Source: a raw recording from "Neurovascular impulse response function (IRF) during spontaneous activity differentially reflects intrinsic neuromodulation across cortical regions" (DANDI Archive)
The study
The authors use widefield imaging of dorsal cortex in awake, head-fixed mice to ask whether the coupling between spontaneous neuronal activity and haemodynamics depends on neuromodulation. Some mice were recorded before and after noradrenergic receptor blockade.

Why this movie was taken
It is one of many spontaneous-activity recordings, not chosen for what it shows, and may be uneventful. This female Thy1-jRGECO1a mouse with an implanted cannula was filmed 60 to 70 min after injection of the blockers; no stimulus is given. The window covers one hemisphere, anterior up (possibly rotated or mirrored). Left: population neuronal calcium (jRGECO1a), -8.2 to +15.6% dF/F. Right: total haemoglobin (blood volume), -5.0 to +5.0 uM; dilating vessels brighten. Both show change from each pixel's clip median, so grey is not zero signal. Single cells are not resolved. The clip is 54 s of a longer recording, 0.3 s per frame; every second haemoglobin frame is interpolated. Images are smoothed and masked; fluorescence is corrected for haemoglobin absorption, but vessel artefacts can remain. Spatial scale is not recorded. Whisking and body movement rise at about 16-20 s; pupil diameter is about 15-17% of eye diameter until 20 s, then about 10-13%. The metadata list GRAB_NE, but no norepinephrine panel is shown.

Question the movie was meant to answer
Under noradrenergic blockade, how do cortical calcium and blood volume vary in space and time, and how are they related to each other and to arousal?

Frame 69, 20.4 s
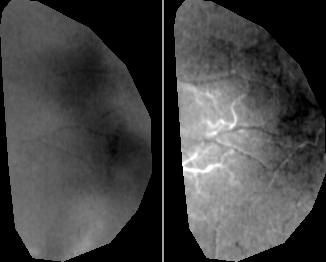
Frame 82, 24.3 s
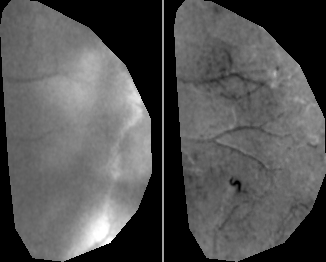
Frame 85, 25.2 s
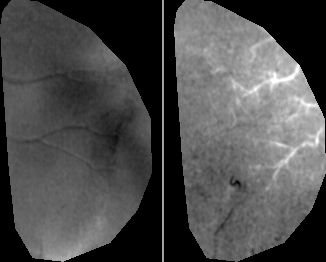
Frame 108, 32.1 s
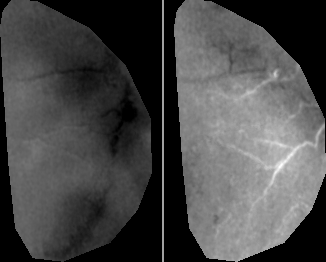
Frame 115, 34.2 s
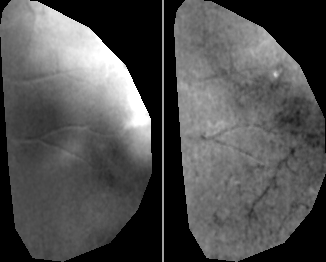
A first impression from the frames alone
A medial-on, anterolateral-off firing pattern recurs, each time followed by medial arterial dilation. Frames: medial or mid-anterior calcium is raised while the anterolateral margin is low or becomes deeply low near 18.3-19.8, at 38.4 and at 49.2 s. Medial or mid-anterior arteries are then filled at 20.4-21.6, 41.1-41.4 and 52.2 s, about 2-3 s later. Anterolateral blood volume is strongly low at 21.6 and 41.1 s and only weakly low frontally near 50.7-52.2 s. The first event follows clear movement and the second slight movement, according to the notes. Inference: this may be a repeating microarousal-like network state that shifts blood between midline-fed and lateral-fed territories without adrenergic signalling. Three events are few, and the medial calcium rise at 38.4 s is modest.

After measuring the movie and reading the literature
Blood volume follows local firing between cortex regions
In one quiet mouse with blocked noradrenaline receptors, blood volume in midline and side-front cortex was partly predicted by each area's own firing about two seconds earlier, and the three reported medial-on, side-off events were a mixed set no commoner than chance.

What came out against the claim first: the proposed recurring state failed its tests, and the full-run, GRAB_NE and EEG tests it needs could not be run on 54 s clips.

The first reader saw medial cortex switch on while the anterolateral (AL) margin went quiet, three times, each followed by filling of medial arteries. Medial blood volume did peak after 3 of 3 events, but medial calcium clearly rose in only 2 of 3: near 38.7 s it was +0.3% while AL was -7.2%. Calcium maps of events 2 and 3 are unrelated (r=0.01). Blood-volume maps of events 1 and 2 match (0.93) but event 3 does not match event 1 (0.21), and in event 3 lateral arteries dilated too, so nothing was exchanged between territories.

Contrast peaks number five, against 4.9 in phase-randomised traces; joint medial-high, AL-low frames are at chance (p=0.36). Medial blood volume rises no more after these peaks than after random times in the main movie (p=0.20), and does so in 1 of 4 others.

What holds is ordinary. Calcium contrast leads blood-volume contrast in 5 of 5 clips. In this clip each region's own calcium predicts held-out blood volume (r=0.67 medial, 0.55 AL), the other region's does not, and leaving out the first event changes little (0.65, 0.56). This is weaker elsewhere: own-region prediction reaches significance in 3 of 4 other movies for each region, fails for AL in this mouse's baseline, and the other region adds information in some clips. Residuals of the two regions also correlate here (0.53). A shared vascular component is therefore present, and a purely local account is claimed for this clip only. Maps like event 1 also occur before injection, giving no support for a drug-specific state. The lag relation is seen; its mechanism is untested.

One loose end: after the clip's only clear movement AL blood volume fell to -4.2 uM, against -1.1 predicted, with display clipping hiding some depth. But a trough this deep arises in 22% of phase-randomised residuals, and the apparent steal from medial cortex vanishes without that epoch.

Median subtraction and a short excerpt can make quiet periods look like suppression and three events look like a series. The nearest work I opened, PMC10592480, reports large anterolateral frontal fluctuations at low arousal, mirrored in haemodynamics, with the same indicator. The dataset abstract describes regional response functions; the paper itself was not found. I conclude, at about 75%, that this is known neurovascular coupling of independently fluctuating regions, grouped by eye into an event.

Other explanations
1. Microarousal-like network state that shifts blood between midline-fed and lateral-fed territories without adrenergic signalling (about 5%). For: movement before event 1 and slight movement near event 2 (metadata); HbT maps E1-E2 r=0.93; AL fall after contrast peaks p=0.055 here and 0.009-0.084 in the others. Against: no movement at event 3 and a different HbT map with lateral arteries dilated; frequency at chance; similar HbT maps pre-injection; residuals correlate positively, not negatively.
2. Movement- or arousal-linked AL constriction, or a global vascular component, added to local coupling at event 1 (about 25% as an add-on for that event). For: AL HbT about 3 uM below either local model after the only clear movement; these are the largest residuals of the clip. Against: one event, chosen afterwards; a trough this deep occurs in 22% of phase-randomised residuals; a linear HRF may underfit deep silence.
3. Vascular steal (about 2%). For: medial calcium precedes AL HbT decrease (r=-0.43, p=0.012; residual r=-0.34). Against: without 15-25.5 s the correlation is 0.04 to -0.02, and medial calcium does not improve AL prediction.
4. Haemoglobin cross-talk or motion as main cause (under 5%). Against: calcium leads HbT by about 2 s with broad maps. Vessel residues remain in calcium frames; motion was not quantified.
5. A mostly shared rather than local vascular drive (about 15% as the main account). For: residual correlation 0.53, and non-local terms help in some other movies. Against: medial and AL HbT are not positively correlated here (r=-0.24), and own-region terms win here.

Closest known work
NEAREST: PMC10592480 (opened, passages), Shahsavarani et al., widefield calcium plus haemodynamics in awake Thy1-jRGECO1a mice. Same: at low arousal the anterior lateral frontal cortex fluctuates strongly and decorrelates from posterior cortex; haemodynamics show the same decorrelation and are a low-pass version of neural activity consistent with a gamma HRF. Differs: no noradrenergic blockade in the passages read, no medial-on/AL-off event class, arteries not singled out. Left as new: only that regional lagged coupling is visible in clips under blockade, which the dataset's own design anticipates.
PMC6284571 (opened, passages): Matsui et al. commentary; transient calcium coactivations become spatially similar haemodynamic ones. Same principle; mainly deoxyhaemoglobin signal, no blockade in the passages read.
PMC7758068 (opened, passages): sleep increases HbT fluctuations and neurovascular coherence in head-fixed mice; no medial/AL contrast in the passages read.
PMC9941497 (opened, passages): arterioles constrict at microarousals; relevant to the event-1 dip; single vessels, no blockade in the passages read.
PMC6893036 (opened, passages): locomotion raises blood volume in limb somatosensory cortex, with no change or a slight reflectance increase in frontal cortex.

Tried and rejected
Contrast-peak counts against phase surrogates and joint medial-on/AL-off frames against circular shifts: no excess in the main or two same-mouse movies. Event-locked medial rise: not above random times in the main movie. Steal: disappears without 15-25.5 s. Excess AL dip: p=0.22. Event-1 HbT template (r>0.6): also at 9.9-11.4 s and 33.3-33.6 s in the main movie, 17.7-18.9 s (r 0.87) in baseline, 42.6-43.8 s (r 0.91) at 30-40 min; event 3 not matched. The tests can detect effects: the same surrogate procedure finds the calcium-HbT coupling.
COULD NOT RUN: the full 10-minute runs, GRAB_NE, event-averaged movement or pupil at fine time resolution, and EEG state; only 54 s clips and 2 s averages are available. Three events are too few to establish an event class either way.
PROCESSING: clip-median subtraction sets which values look 'on' or 'off' and can make a quiet baseline look like suppression; a 54 s excerpt limits independent events; masking, smoothing and interpolation of every second HbT frame smooth time courses; haemoglobin correction can imprint vessels on calcium. None easily makes a 2 s calcium lead in 5 of 5 clips, but grouping three events by eye from an excerpt could produce the reported recurrence. ROIs in other mice are geometric, so area identity is approximate.

